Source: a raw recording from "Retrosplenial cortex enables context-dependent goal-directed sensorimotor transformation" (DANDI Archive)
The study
Thirsty head-fixed mice learn to lick for water within 1 s of a brief whisker deflection, but only while one of two background noises plays; licking after a tone is always rewarded. The authors ask how context changes the flow of cortical activity from sensation to movement.

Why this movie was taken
It is one of many session excerpts, not chosen for what it shows. Awake mouse RD041, left dorsal cortex, widefield through the cleared skull; GCaMP6f in layer 2/3 excitatory neurons (line inferred). One panel, dF/F: brighter means more population calcium, but blood volume also alters brightness (uncorrected). No single cells resolved. Anterior right, lateral up, midline along the bottom; top right is outside the brain and may flicker with movement. Approximate positions (% from left, top): whisker S1 (36,42), whisker S2 (34,26), auditory (26,18), tongue/jaw M1 (74,52), whisker M1/M2 (70,81), retrosplenial (43,90). 200 frames, 0.15 s each (15 raw frames averaged), 0-29.85 s; each pixel's 25th percentile subtracted; -1.2% black, +1.8% white; pixels 27.8 µm, enlarged 2x. Pink noise (whisker not rewarded): 2.9 s whisker deflection, first lick ~3.6 s, no water; 10.8 s no-stimulus trial; 19.7 and 28.7 s tones; no lick response in these three. Other movements unlisted.

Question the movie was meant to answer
Does cortical brightness change around the whisker, tone and no-stimulus trials, where and when, and does it also change between them?

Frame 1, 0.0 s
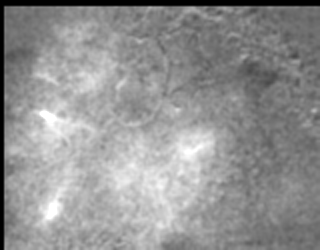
Layer 2/3 excitatory neurons across the left dorsal cortex carry GCaMP6f, so each patch reports the pooled calcium of many cells and their processes. When a whisker is deflected, trigeminal and thalamic relays drive whisker S1, which projects to whisker S2 and whisker motor cortex; tones engage auditory cortex, and licking recruits tongue/jaw motor cortex. In other studies, whisking, posture and arousal also drive much of the dorsal cortex without any stimulus. Here, pink noise tells the mouse that a whisker deflection earns no water, while a tone still does. The trials test whether the deflection at 2.9 s nevertheless spreads from sensory to motor areas.

No listed stimulus has arrived yet, but the cortex is already unevenly active. Signal is raised in medial parietal cortex between whisker S1 and the midline, in a patch farther forward that is probably limb somatosensory or adjoining motor cortex, and in posterior, probably visual, territory and near auditory cortex. Whisker S1 and tongue/jaw M1 are comparatively quiet. This pattern suggests spontaneous or movement-related activity, though one frame cannot separate them. The brightest posterior spots follow branching vessels, and faint paired light and dark edges mark the skull margin, so the brain was probably already shifting and motion or blood accounts for much of that posterior signal.

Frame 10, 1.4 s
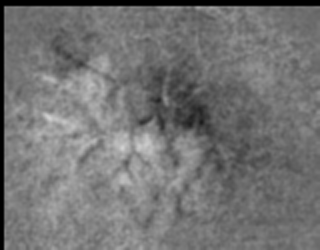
Before any stimulus, the cortex is already producing brief, shifting bouts of activity. The medial parietal signal breaks into two small foci, fades by 0.6 s, then returns at 0.9 s. By 1.2 s it is strongest just medial to whisker S1 and in the more anterior, probably limb sensorimotor, patch. Their compact, shifting shapes fit neuronal calcium; speed alone would not prove it, because a calcium-insensitive GFP mouse from the same study also brightens within 0.15 s, though far more uniformly. Spontaneous activity or unlisted movement could drive them.

Paired light and dark edges along vessels and the skull margin disappear between 0.6 and 0.9 s, so the brain was probably shifting and then settled, which suggests that the mouse had just moved.

Tissue along a vessel near auditory cortex begins to darken by 0.9 s. By 1.4 s activity has dimmed while branching vessels and tissue anterior to whisker S1 darken. Vessel dilation after earlier activity probably lets more blood absorb light, although reduced calcium could add to the diffuse darkening.

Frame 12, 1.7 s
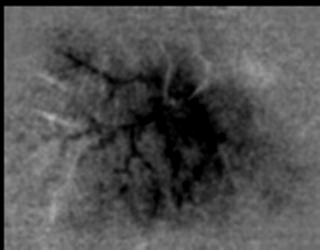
Blood is probably filling the cortex's surface arteries and the tissue they feed, masking much of the calcium signal. The darkening begins in tissue anterior to whisker S1, deepens there by 1.5 s, and by 1.7 s traces a connected tree reaching back toward auditory cortex, around whisker S1 and toward the midline. Vessels darken along their length without the paired edges that suggested motion earlier, and a few thin vessels stay bright; those are probably veins, which dilate less. A similar dark arterial tree grows in a calcium-insensitive GFP mouse from this study, starting a little over a second after a lick. In awake mice, dilation spreads back from arterioles to surface arteries, which are widest 1.3-2 s after a brief whisker stimulus begins (PMC7481125). That delay points to the activity, and probable movement, at 0-0.3 s rather than to the 1.2 s peak. The darkest region also reaches lateral to those active patches, so arousal-related dilation is possible.

The foci medial to whisker S1 fade by 1.5 s, probably partly through calcium decay, then sink further with the surrounding tissue. Reduced firing may contribute, but cannot be separated from absorption by blood. No stimulus has come, so the coming whisker response will start from a shifting baseline.

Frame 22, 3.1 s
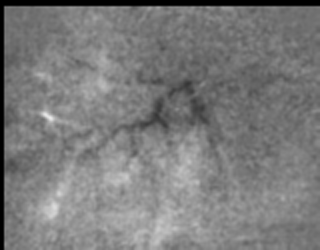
The deflection at 2.9 s probably drives a sensory volley in whisker cortex, followed within about 0.15 s by a wider wave. By 3.0 s a strip from whisker S2 through whisker S1 into medial parietal cortex brightens, S1 by about 0.7%, while the probable limb area gains less than half as much. By 3.1 s the limb area leads, jumping 1.3%, with more toward the midline and posteriorly. Touch reaching S1 and S2 first, then spreading widely, is what another whisker task shows (PMC8285666). A rewarded trial from this same mouse has the same order. The later wave could equally be movement or arousal provoked by touch. Tongue/jaw M1 rises about 0.5% without a focus of its own, so no lick-specific signal is evident yet. A posterior vessel streak brightens, so motion may contribute.

Beforehand, blood kept filling the tissue until about 2.1 s, when the darkening covered the patches active at 0-0.3 s and 1.2 s. That strengthens its link to earlier activity. Signal then recovered in a step at 2.4 s, with tissue between arteries leading, and stayed level until 2.9 s, so the jump after the touch is not a continuation of that recovery. Arteries stay dark at 3.1 s, so they probably remain dilated.

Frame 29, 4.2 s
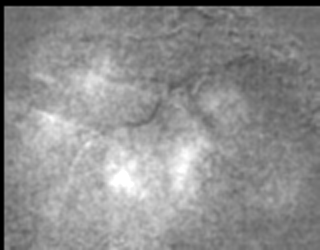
The mouse turns the deflection into a lick, probably a mistaken one, since pink noise means no water, and layer 2/3 activity now follows movement more than touch. Dark spots at the posterior edge and a bright vessel streak appear from 3.3 s, and paired vessel edges at 3.5-3.6 s show brain motion, so the mouse was probably moving before the first lick at about 3.6 s. The anterior, probably limb, area flares at 3.5 s, which would suit postural adjustment. At lick onset, compact foci flare in medial parietal cortex and behind whisker S2, with a posterior, probably visual, patch; core whisker S1 stays comparatively dim. About 0.7 s after the touch, these are too late for the first sensory volley, so whisking, body movement or arousal probably contributes.

By 4.1 s a new patch appears between tongue/jaw S1 and tongue/jaw M1, persisting at 4.2 s, when tongue/jaw M1 itself has risen by about three quarters as much. Orofacial sensory and motor cortex probably act together here, driven by tongue and jaw contact and movement. Whisker S1 brightens at the same time, so the rise is not confined to the face area. The diffuse patches outlast the motion. The dark arterial tree has largely faded, suggesting that its earlier dilation is subsiding.

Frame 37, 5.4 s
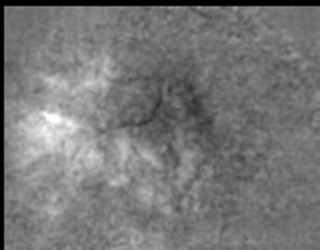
After the lick, layer 2/3 activity withdraws from the front of the map, then medial and posterior cortex surge again before fading, while a second wave of blood filling develops. The orofacial patch fades by 4.3 s and is gone by 4.7 s, and tongue/jaw M1 falls with it, so this was a brief event. The medial parietal patch shrinks to a compact core by 4.8 s. At 5.0-5.1 s posterior, probably visual, cortex flares most strongly, the limb area rises again and parietal signal broadens; all then drop sharply by 5.4 s, when posterior cortex remains strongest. The vessel streak and dark spots at the posterior edge that accompanied movement around the lick return at 5.0 s, so a second movement probably accompanies this surge.

From 4.3 s arteries and tissue anterior to whisker S1 darken again, as at 1.5-1.7 s, over a second after the post-whisker rise. Its recurrence favours arterial dilation triggered by activity or arousal. By 5.4 s fine dark lines divide the medial parietal area, so probably smaller arteries are filling there, exaggerating the calcium decline.

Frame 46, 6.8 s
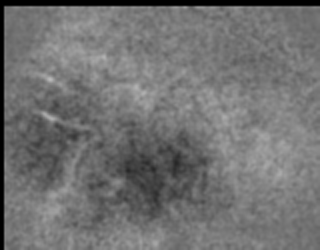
Between trials, layer 2/3 neurons become active again with no listed stimulus. By 5.7 s activity rises in lateral cortex, with one focus near auditory cortex and another just behind whisker S2, and in medial parietal cortex. With no tone, auditory-area activity probably reflects spontaneous firing, movement or self-made sound.

At 6.0 s nearly the whole map, tongue/jaw M1 included, brightens by about 0.4% within 0.15 s. The step is much more even than the other rapid rises so far, and resembles those of a calcium-insensitive GFP mouse from this study, so blood or another non-neural change probably contributes much of it; the stronger lateral and posterior part may still be calcium. Posterior and medial signal collapses by 6.3 s, then medial parietal and anterior limb territory darkens, followed by visual cortex at 6.6-6.8 s. Having just been active, these areas are probably filling with blood, although reduced firing may add to the dimming. The darkening is diffuse, suggesting filling of small vessels, while probable veins stay bright. Auditory cortex, though active, darkens little, so activity and blood filling do not match everywhere.

The arterial tree around whisker S1 is lost largely in the same 6.0 s step, so ebbing dilation alone may not explain it. Frontal cortex near tongue/jaw M1 keeps its small rise.

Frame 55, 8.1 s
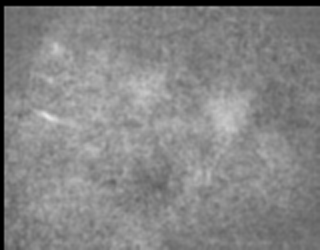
Between trials, layer 2/3 activity shifts from lateral cortex to a band reaching the face area, while the blood-darkened medial cortex recovers. A focus at the back of auditory cortex flares at 6.9 s without a tone. By 7.2 s patches appear in front of whisker S2 and beside tongue/jaw M1, and by 7.7-7.8 s they form a near-continuous band. At 8.1 s the patch between tongue/jaw S1 and M1 is strongest, close to the orofacial activity after the lick, and tongue/jaw M1 brightens with it. Facial movement or unlisted licking could drive it, but spontaneous firing would fit too, so this recurrence weakens any specific link to lick contact.

Medial parietal cortex is darkest at 6.8-6.9 s and recovers to a small residual patch by 8.1 s, probably as blood drains. However, recovery is stepped: medial cortex lightens by 7.2 s, slips back at 7.4 s and rises again at 7.7 s, and visual cortex flickers similarly, dipping at 7.5-7.8 s. These steps are faster than drainage usually is, so brief calcium bursts may ride on it, with motion or rapid blood changes possible contributors.

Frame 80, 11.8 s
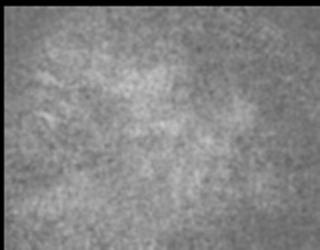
Spontaneous or movement-linked activity in layer 2/3 continues up to the no-stimulus trial, and that trial produces no broad response like the one after the whisker deflection. Posterior, probably visual, cortex brightens by 8.7 s and dims by 9.3 s. Auditory cortex flares at 8.9 s, and a band from there toward the front of whisker S2 stays raised. At 9.9-10.1 s a much stronger posterior focus flares and is gone by 10.7 s. The persistent vessel streak there suggests some motion or blood signal, but the diffuse halo around it fits local calcium. From 10.4 to 10.9 s auditory cortex and tissue just anterior to it are active without a tone, straddling the 10.8 s trial time.

After 10.9 s, lateral and posterior signal falls. Posterior cortex is darker at 11.3 s, probably because blood fills it after the flare, with reduced firing possibly adding. A small focus anterior to whisker S1 at 11.3 s gives way to modest, patchy activity around whisker S1/S2 and the limb area by 11.8 s. Since nothing touched the whisker, similar late activity elsewhere cannot be attributed to touch alone. Tongue/jaw M1 shows no clear change around the trial, and its lateral neighbour weakens.

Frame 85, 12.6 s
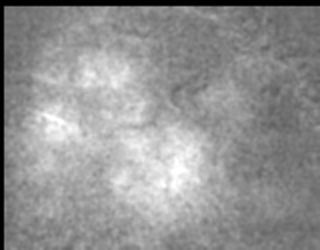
Without any touch or tone, layer 2/3 neurons build a burst as broad as the one after the whisker deflection, so such a pattern does not need a stimulus. It starts about 1.2 s after the no-stimulus trial, too late to count as a prompt response. By 12.2 s auditory cortex and a posterior, probably visual, focus have flared. The posterior focus is the site active at 9.9 s, and it outlasts the auditory patch, which fades by 12.4 s. Medial parietal cortex brightens modestly at 12.0 s and condenses into foci by 12.4 s. Within the next 0.15 s the anterior, probably limb, area surges most, joined by medial parietal cortex, tissue behind whisker S2 and, less strongly, whisker S1.

At 12.6 s weak paired edges mark a vessel anterior to whisker S1, so the brain was probably starting to shift as the surge came. The mouse may have moved, and movement or arousal could drive the neurons; motion alone would not produce such diffuse patches. Tongue/jaw M1 rises only slightly. The burst shows that the broad wave at 3.1 s need not be touch itself. However, whisker S1 and S2 rose before the limb area then and rise with it here, so that earlier order still favours a brief touch response.

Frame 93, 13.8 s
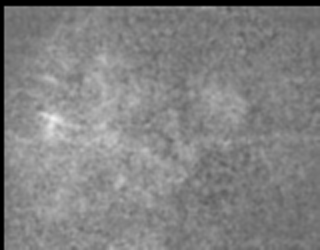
The burst peaks and collapses within about half a second, probably around a bout of movement. At 12.8 s signal is strongest in the anterior, probably limb, area, with medial parietal and posterior cortex also high. At 12.9-13.1 s the posterior vessel streak and edge spots seen around the lick return, and paired edges along vessels and the skull margin show a larger brain shift. The limb focus starts before the peak of this shift and outlasts it, shrinking forward and laterally by 13.2 s and fading by 13.3 s. Limb movement or postural adjustment would fit, but no behavioural record confirms it.

By 13.5-13.7 s medial parietal cortex briefly rekindles, along with tissue behind whisker S1 and the probable orofacial patch, then most of it dims by 13.8 s. This local rebound fits renewed firing better than blood draining alone. Darkening just in front of the limb area at 13.8 s may be early blood filling. The posterior focus persists, but its vessel alignment leaves blood or motion possible. Tongue/jaw M1, slightly raised at 12.8 s, settles back by 13.2 s.

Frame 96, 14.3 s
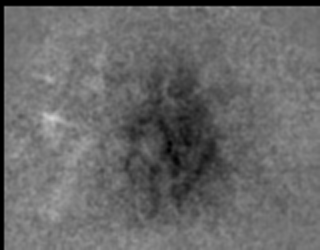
Blood is probably rushing into the cortex that has just been most active. Darkening starts in and around the probable limb area by 14.0 s, deepens sharply by 14.1 s, and by 14.3 s spreads laterally in front of whisker S1 and backward into medial parietal cortex. Branching dark segments within a diffuse shadow suggest arteries and finer vessels filling together, without the paired edges of brain motion.

The limb area's activity peaked near 12.8 s, so the delay of just over a second and the close overlap fit activity-driven dilation better than the more lateral filling at 1.5-1.7 s did. The early darkening in front of the limb area at 13.8 s was probably the leading margin of this response.

Calcium decay and reduced firing may add to the fall: the orofacial patch has faded by 14.0 s, and a small medial parietal focus by 14.3 s. The posterior focus narrows to its vessel streak. Tongue/jaw M1 dims by about half a percent, less than half as much as the limb area, so the filling is centred behind it.

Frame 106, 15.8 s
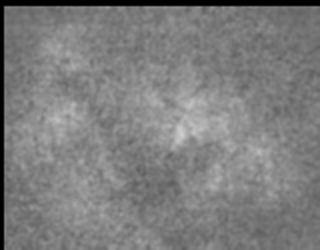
The blood filling peaks and then recedes, and layer 2/3 activity re-emerges from beneath it. By 14.6-14.7 s darkness is deepest in the limb area and medial parietal cortex and reaches whisker S1/S2 and posterior cortex. That spread, nearly 2 s after the 12.8 s peak, fits dilation extending beyond the most active tissue, while thin vessels that stay bright are probably veins.

Lateral cortex recovers sharply by 15.0 s, whereas the limb and medial parietal core stays dark through 15.5 s. Blood draining probably dominates there, but the rapid lateral rebound suggests that calcium rises or firing resumes too. Auditory cortex flares at 14.7 s without a tone, and its posterior part stays active through 15.5 s, so neural activity continues during the filling.

By 15.6 s the region around tongue/jaw S1, anterior to whisker S1, brightens strongly together with posterior, probably visual, cortex and, more weakly, anterolateral motor cortex medial to tongue/jaw M1; all persist at 15.8 s. Their separate, local shapes fit a new spontaneous or movement-linked burst better than drainage, with no listed stimulus. Facial movement is a natural candidate for the tongue/jaw and motor pair.

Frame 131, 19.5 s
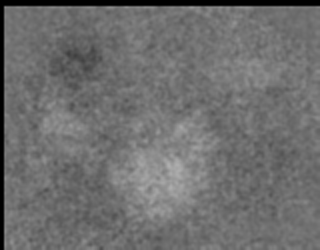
Layer 2/3 activity between trials moves from the face area to auditory cortex, then erupts in medial sensorimotor cortex, all before the 19.7 s tone. The tongue/jaw burst peaks at 16.1-16.2 s between tongue/jaw S1 and M1, which brightens with it. That area dims by 16.7 s, revives at 17.1-17.6 s, falls at 18.0 s, flickers at 18.3 s and is darker than its surroundings by 18.8 s. Facial movement could drive these repeated bouts, though spontaneous firing would also fit.

Auditory cortex flares at 17.9 s and 18.3 s without a listed tone, stays raised to 18.8 s and falls at once by 18.9 s; by 19.5 s the same place is darkest. This close overlap after about 1.2 s suggests local arterial dilation, with suppressed firing possibly adding. The tone will reach it from this lowered baseline, which could mask a response.

A focus anteromedial to whisker S1 appears at 18.9 s, and at 19.1 s the probable limb area and medial parietal cortex surge together, the limb area by 0.9% within 0.15 s. Posterior cortex joins at 19.2 s. The burst holds to 19.3 s and is more than half gone at 19.5 s. Its layout resembles the unprompted 12.6 s burst, and a faint brain shift at 19.1 s suggests another movement. Its decay and blood aftermath will overlap the tone.

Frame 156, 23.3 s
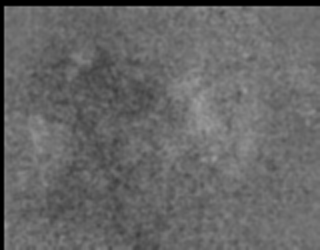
The rewarded tone at 19.7 s evokes at most a small auditory response, and no broad wave toward motor cortex follows. The auditory site, darkest at 19.5-19.7 s, rises by about 0.4% to a slightly bright state at 20.1 s while its surroundings dim. That fits a tone response, but blood draining could produce it and this area has also flared without tones. Posterior cortex and the limb area darken by 20.1 s, about a second after their burst, so calcium decay and blood filling probably combine. Tongue/jaw M1 stays quiet then, matching the absence of a lick response.

From 20.9 s, over a second after the tone and probably too late for a direct response, neurons brighten in a band from whisker S1 to tongue/jaw S1. At 21.0 s a compact focus flares near the whisker S1/S2 border and the limb area joins; by 21.3 s patches remain behind whisker S1 and near tongue/jaw S1, with weaker signal reaching tongue/jaw M1. Unlisted whisker or facial movement could drive this, or spontaneous firing. A focus just anterior to whisker S1 follows at 22.1 s and fades by 22.6 s, and auditory cortex flares at 22.2 s without a tone.

Auditory cortex darkens by 22.8-22.9 s, and by 23.3 s darkness spreads across whisker S2 and medially, covering the earlier focus behind whisker S1, as blood filling would predict. Tissue anterior to whisker S1 is active again.

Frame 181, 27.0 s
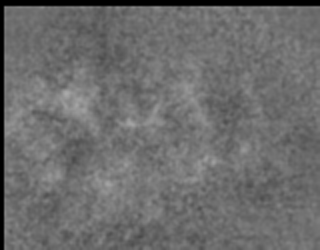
Layer 2/3 activity moves across the cortex without a listed stimulus, and flickering darkening follows. Auditory cortex flares strongly at 23.7 s without a tone, together with tissue anterior to whisker S1, and stays bright until 24.6 s. From 24.4 to 25.1 s frontal activity broadens to include tongue/jaw M1, about as strongly as at 16.2 s. It concentrates in front of whisker S1 by 25.2 s, with a weaker band in frontal motor cortex, then medial to whisker S1 and in the limb area by 25.8 s. Facial then limb movement could produce this sequence, but so could spontaneous firing.

Auditory cortex is dark by 25.2 s, about 1.5 s after its flare peaked, again fitting local dilation. At 26.4 s darkness covers whisker S1/S2, medial parietal and posterior cortex, but it largely lifts within 0.15 s, then returns over posterior cortex by 26.9 s. Such brief swings are not slow blood filling alone; synchronous pauses in firing or rapid non-neural changes, which also occur in a calcium-insensitive GFP mouse, may be superimposed on it. Small foci near auditory cortex still break through.

By 27.0 s posterior tissue recovers and a patch behind whisker S1/S2 brightens, faster than blood drainage alone would suggest. The 28.7 s tone will again meet an unsettled baseline.

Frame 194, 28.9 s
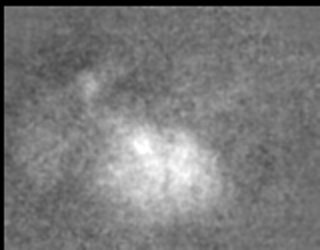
Layer 2/3 neurons in medial parietal cortex and the probable limb area surge together within about a quarter second of the 28.7 s tone. The rise is diffuse and local and lacks the paired vessel edges of brain motion, so it is probably calcium rather than a general blood change. Both areas were already slightly raised at 28.7 s. They surged in much the same layout at 12.6-12.8 s and at 19.1 s, the latter 0.6 s before a tone. The tone may therefore have triggered orienting or body movement, or a spontaneous burst may have coincided with it. Tongue/jaw M1 stays quiet, matching the absence of a lick response.

Auditory cortex shows no clear tone response: it only lightens from its darkest state and remains mostly dark at 28.9 s, with one small focus brightening behind whisker S2. It had flared without a tone at 27.6-27.8 s, then darkened by 28.5 s along with posterior cortex. This again fits local blood filling after about a second, which could mask a tone response. Posterior cortex recovers from its darkness by 28.8-28.9 s, probably from weak accompanying activity.

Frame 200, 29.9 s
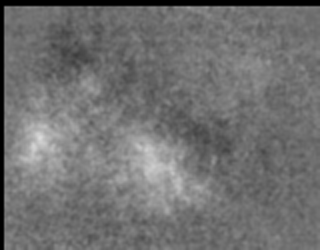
Layer 2/3 neurons finish their medial burst while posterior cortex takes over, and blood is probably starting to fill the limb area. Medial parietal cortex and the limb area peak at 29.1 s, with the focus behind whisker S2. That focus fades by 29.4 s; the medial patches dim by 29.7 s but remain raised. Posterior, probably visual, cortex rises from 29.1 s and condenses into a focus by 29.6 s, when motion looks slight. Continuing body movement or arousal would fit, and tongue/jaw M1 stays quiet.

By 29.9 s a dark band overlaps the limb area's anterolateral edge, resembling the early filling at 13.8 s. Auditory cortex, lighter at 29.1 s, darkens again to its deepest at 29.7 s, about two seconds after its flare. Surface arteries in awake mice are widest 1.3-2 s after a brief stimulus begins (PMC7481125), so earlier dilation may still explain it, although the interruption leaves room for blood filling after a masked tone response, or for reduced firing.

Across this excerpt, broad bursts occurred with and without stimuli, so these single trials cannot separate sensory responses from ongoing activity.

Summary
Layer 2/3 excitatory neurons in dorsal cortex fire together in shifting regional bursts. Their GCaMP6f signal is mixed with blood absorption and some brain motion. Medial parietal and probable limb areas were already active at 0.0 s, then dimmed as arteries and tissue probably filled with blood (1.4-2.1 s). After the 2.9 s whisker deflection, whisker S1/S2 and medial parietal cortex brightened first (3.0 s), then the limb area and much of cortex (3.1 s). Parietal, limb and posterior foci flared around the 3.6 s lick, a probable orofacial patch followed at 4.1 s, and posterior, parietal and limb cortex surged again at 5.0 s. Lateral, face-related and posterior areas then took turns. An equally broad burst at 12.0-12.8 s, over a second after the no-stimulus trial, accompanied brain shifts that suggest movement; blood filling probably followed at 14.0-14.7 s. Tongue/jaw cortex burst at 15.6-16.2 s, and limb and parietal areas at 19.1 s, just before the 19.7 s tone, after which dark auditory cortex barely brightened. Further unprompted activity filled 21-27 s. Parietal and limb areas surged near the 28.7 s tone and posterior cortex followed, while auditory cortex stayed dark.

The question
Partly. Brightness clearly changes around trials and between them. After the deflection, whisker S1 makes its largest rapid rise of the clip (about 0.7% by 3.0 s), together with S2 and medial parietal cortex and one 0.15 s sample before the limb area's jump. A rewarded trial from the same mouse shows this order, so a touch response is likely; the wider wave may be movement or arousal. The no-stimulus trial has no prompt broad response, but a similar burst arises later (12.6 s), with whisker S1 and limb area rising together. The first tone brings at most a small auditory rise (20.1 s); the second is followed by a parietal-limb surge (28.9 s). Similar surges occur without a tone (12.6, 19.1 s). Tongue/jaw M1 has no strong burst of its own but brightens with the neighbouring face area after the lick (4.2 s) and without any stimulus (8.1, 16.2, 24.4-25.1 s). Single trials with uncorrected blood signal and few movement records cannot establish what each stimulus caused, or the effect of context.

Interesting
1. The limb area darkens one to two seconds after surging (12.8 to 14.4 s; 19.1 to 20.1 s). Auditory cortex does so after its later flares (18.3 to 19.6 s; 22.2 to 22.9 s; 23.7 to 25.2 s; 27.7 to 28.5 s), but little after those at 6.0, 8.9 and 10.5 s. This probably reflects local arterial dilation: surface arteries in awake mice are widest 1.3-2 s after a brief stimulus begins (PMC7481125), and a calcium-insensitive GFP mouse from this study shows a similar dark arterial tree. I am fairly confident for the limb area, less so for auditory cortex; interleaved calcium-independent illumination or reflectance imaging would test it.

2. Auditory cortex flares repeatedly without a listed tone (6.9, 8.9, 10.5, 12.2, 14.7, 18.3, 22.2, 23.7, 27.6 s). Self-made sound, fluctuations in the pink noise, movement or spontaneous firing could drive it; in other work, some layer 2/3 auditory neurons change activity with spontaneous whisking and body twitches (PMC13326863). I am confident that it recurs but not of its cause. Microphone and face-video recordings, with the noise sometimes muted, would help separate these.

3. Medial parietal and limb areas often rise together, with or without a stimulus (0.0, 4.2, 5.1, 12.6, 19.1, 28.9 s). Signs of brain motion accompany several of these bursts, but not clearly the last. They may form a movement- or arousal-linked network. Confidence is moderate, because shared blood signal or motion could inflate the coupling, and fast, nearly uniform steps such as that at 6.0 s also occur without a calcium indicator. Blood-corrected imaging aligned to body video and pupil size, over many sessions, would test it.

